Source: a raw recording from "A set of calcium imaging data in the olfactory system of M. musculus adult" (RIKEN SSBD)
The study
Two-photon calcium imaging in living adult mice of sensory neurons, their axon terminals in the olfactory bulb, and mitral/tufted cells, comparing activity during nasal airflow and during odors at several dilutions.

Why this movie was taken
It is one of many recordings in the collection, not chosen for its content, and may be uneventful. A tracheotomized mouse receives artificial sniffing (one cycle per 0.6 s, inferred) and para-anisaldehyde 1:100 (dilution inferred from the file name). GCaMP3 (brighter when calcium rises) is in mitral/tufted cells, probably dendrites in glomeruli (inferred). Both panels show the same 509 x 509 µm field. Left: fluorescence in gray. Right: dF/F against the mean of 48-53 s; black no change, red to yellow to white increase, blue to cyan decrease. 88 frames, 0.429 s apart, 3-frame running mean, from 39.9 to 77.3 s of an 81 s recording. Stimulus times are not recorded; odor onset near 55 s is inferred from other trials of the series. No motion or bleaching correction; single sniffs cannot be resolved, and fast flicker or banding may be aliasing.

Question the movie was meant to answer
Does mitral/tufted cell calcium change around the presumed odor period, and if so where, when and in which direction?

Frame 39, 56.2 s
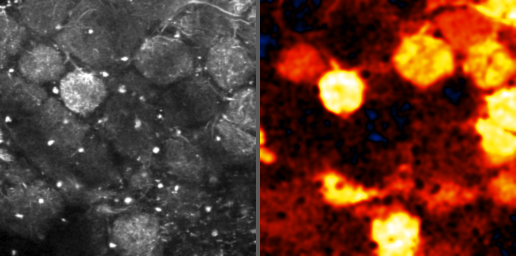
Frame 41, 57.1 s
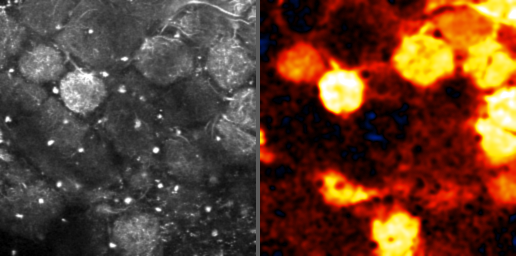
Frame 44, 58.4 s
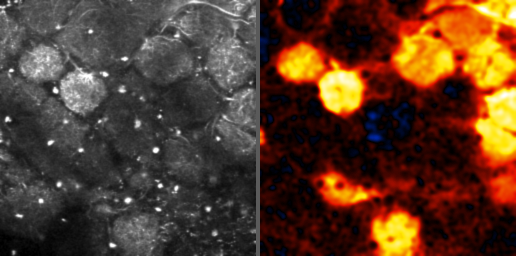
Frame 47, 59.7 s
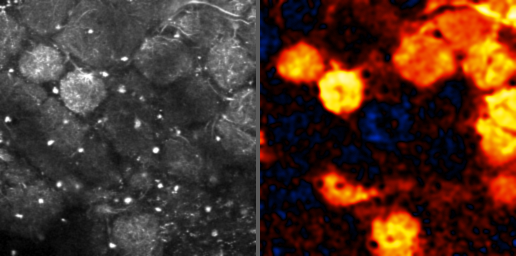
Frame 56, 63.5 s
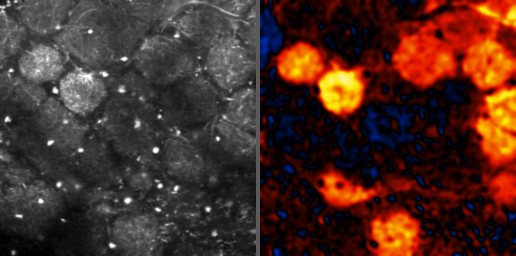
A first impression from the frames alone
The offset-responding glomerulus looks weakly suppressed early in the odor and starts climbing before the odor response ends. Seen: faint below-reference patches lie on or close to this glomerulus from about 56.7 to 61 s. It then rises slowly from about 63 s to about 9% at 67.4 s, and to 17-18% at 68.3-68.7 s as the others collapse. The notes called it silent during the main response. Inference: suppression followed by ramping release fits inhibition that weakens as its neighbours adapt and then ends with the odor. A pure receptor offset response would not begin four seconds early. The early dip is close to noise.

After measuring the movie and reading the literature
A quiet glomerulus ramps before odor ends
In one mouse, one cluster of odor-processing nerve-cell branches stays almost silent when an odor starts, slowly brightens in the second half of the odor, and jumps when the odor stops, in three of three repeats; the supposed early dip below resting level appears in only one of the three.

What causes this signal cannot be tested here: there is no sensory-terminal movie, no change of odor duration, no drug and no blank. What follows concerns one glomerulus in three trials of one field.

That glomerulus, cut by the upper edge just above the late-recruited one, does two things in 3 of 3 trials. When the strong glomeruli switch on at about 55 s it hardly changes. Later in the odor it climbs, to 9.3, 6.8 and 6.5% at 65.2-66.6 s. As the strong glomeruli collapse it jumps to 21, 17 and 14%, then decays over seconds. My first ROI could have favoured a ramp, so I repeated the measurement with regions chosen from the offset step of the other trials and with a hand-drawn outline. The ramp stayed, at 0.5-1.4% per second, above every baseline slope measured with the same regions. Averaging three frames cannot create a rise lasting seconds, and simulated drift is too small. Nearby bright points do dim and the local texture changes slightly, so a small movement contribution is not fully excluded. The start is uncertain: fits give about 61 s, threshold crossings 62-65 s.

A dip below resting level is present in 1 of 3 trials: trial 2, -1.7% at 59.2-60.5 s. Against my reading, subtracting a large neighbour leaves an early deficit of about 1-2.5% in 3 of 3 trials. That may be weak suppression, or merely glow or a response in the neighbour. The early suppression is therefore not established, and not excluded.

The proposed cause was inhibition that fades as neighbours adapt and ends with the odor. The timing fits. Two observations weaken it: the lack of a repeatable dip below rest, and one suppressed-looking glomerulus near the field centre that stays down in trials 2 and 3 until the odor ends, with no ramp. A single counterexample, chosen by eye and weak in trial 1, cannot rule the idea out.

A plainer account is slow build-up over repeated sniffs. The nearest paper I opened, PMC8059884, shows mitral/tufted dendrites in mice with facilitating responses; at high concentration strong glomeruli adapt while weak ones increase, already in their glutamate input. Build-up does not explain the offset surge, but OFF responses are published too (PMC13066794; PMC3578271). Only the pairing in one glomerulus was not found in the passages read, so this is a new case of known kinds. The source paper was not found and may plot it.

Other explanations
1. Release from lateral inhibition as neighbours adapt (the reader's reading), about 28%.
For: the early glomerulus declines from about 100 to 65-70% over the ramp and the surge comes at its collapse; neighbour-subtracted early deficit of 1-2.5% in 3 of 3.
Against: dip below reference in 1 of 3 only; the one suppressed-looking glomerulus examined does not ramp in trials 2 and 3 and rises at offset (one example, chosen by eye; in trial 1 it drifts from -1.2 to 0.9%); fluctuations do not mirror the late or early glomerulus (r -0.12 to 0.23), a weak test after smoothing. A dim, quiet glomerulus may hide suppression.

2. Receptor-level cause (sensory neurons blocked or antagonized at high odor, or slow odor build-up), about 15%.
For: could give ramp and surge. Against: build-up alone predicts no surge. No sensory-terminal movie, so untested.

3. Local movement, focus change or stray light, about 5%.
For: nearby points fall and texture correlation drops slightly. Against: simulated drift is too small, other bright points are stable, the signal is bounded by the glomerulus, repeated and reversible, and nearby active glomeruli decline meanwhile.

4. Temporal smoothing of the surge, under 2%. A 3-frame mean reaches back 0.43 s; the slope measured to 66.1 s remains.

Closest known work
Nearest: PMC8059884 (opened by passages), glutamate and calcium on mouse mitral/tufted dendrites. Same: slow facilitating responses; at high concentration in awake mice strong glomeruli adapt more and weak ones increase slowly; glutamate and calcium patterns agree (r 0.87-0.90). Differs: odors of 2-4 s; no ramp plus offset surge in the passages read.

PMC13066794 (opened by passages), mouse mitral/tufted dendrites in glomeruli. Same: OFF responses, in ensembles nearly exclusive of ON. Differs: GCaMP6f, 5 s odors; no pre-offset ramp in the passages read.

PMC3578271 (opened by passages). Same: OFF responses that track stimulus duration, 3% of responding cells and 2% of responding glomerular regions. Differs: juxtaglomerular cells, synthetic dye, typically 2 s pulses.

PMC11908152 (opened by passages): suppressed and non-monotonic mitral/tufted glomeruli; nothing on offset in the passages read.

PMC8127944 (opened by passages): cites inhibitory rebound as the reason to include 1 s after a plume; no such trace in the passages read.

PMC7335155 (abstract only): antagonism in mouse sensory neurons, relevant to rival 2.

Left as new: only the pairing of a slow in-odor ramp with an offset surge in one glomerulus.

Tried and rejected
- ROI thresholded from trial 2 leaked into the big neighbour (2870 px); replaced. The replacement used an early window, so cross-trial and hand-drawn ROIs were added; the ramp survived.
- Lateral drift simulated: too small. Axial change tested only indirectly with bright points and texture.
- Ramp only in the bright corner: rejected, it remains without the corner at 0.5-1.2 %/s. The body's ramp and offset maps correlate 0.63/0.30/0.17, so the same pixels are not shown to carry both.
- Mirror-image fluctuations with neighbours: none, weak test.
- Offset peak falls over trials 1 to 3 (20.7/17.4/13.5%); not pursued, three trials and order inferred.

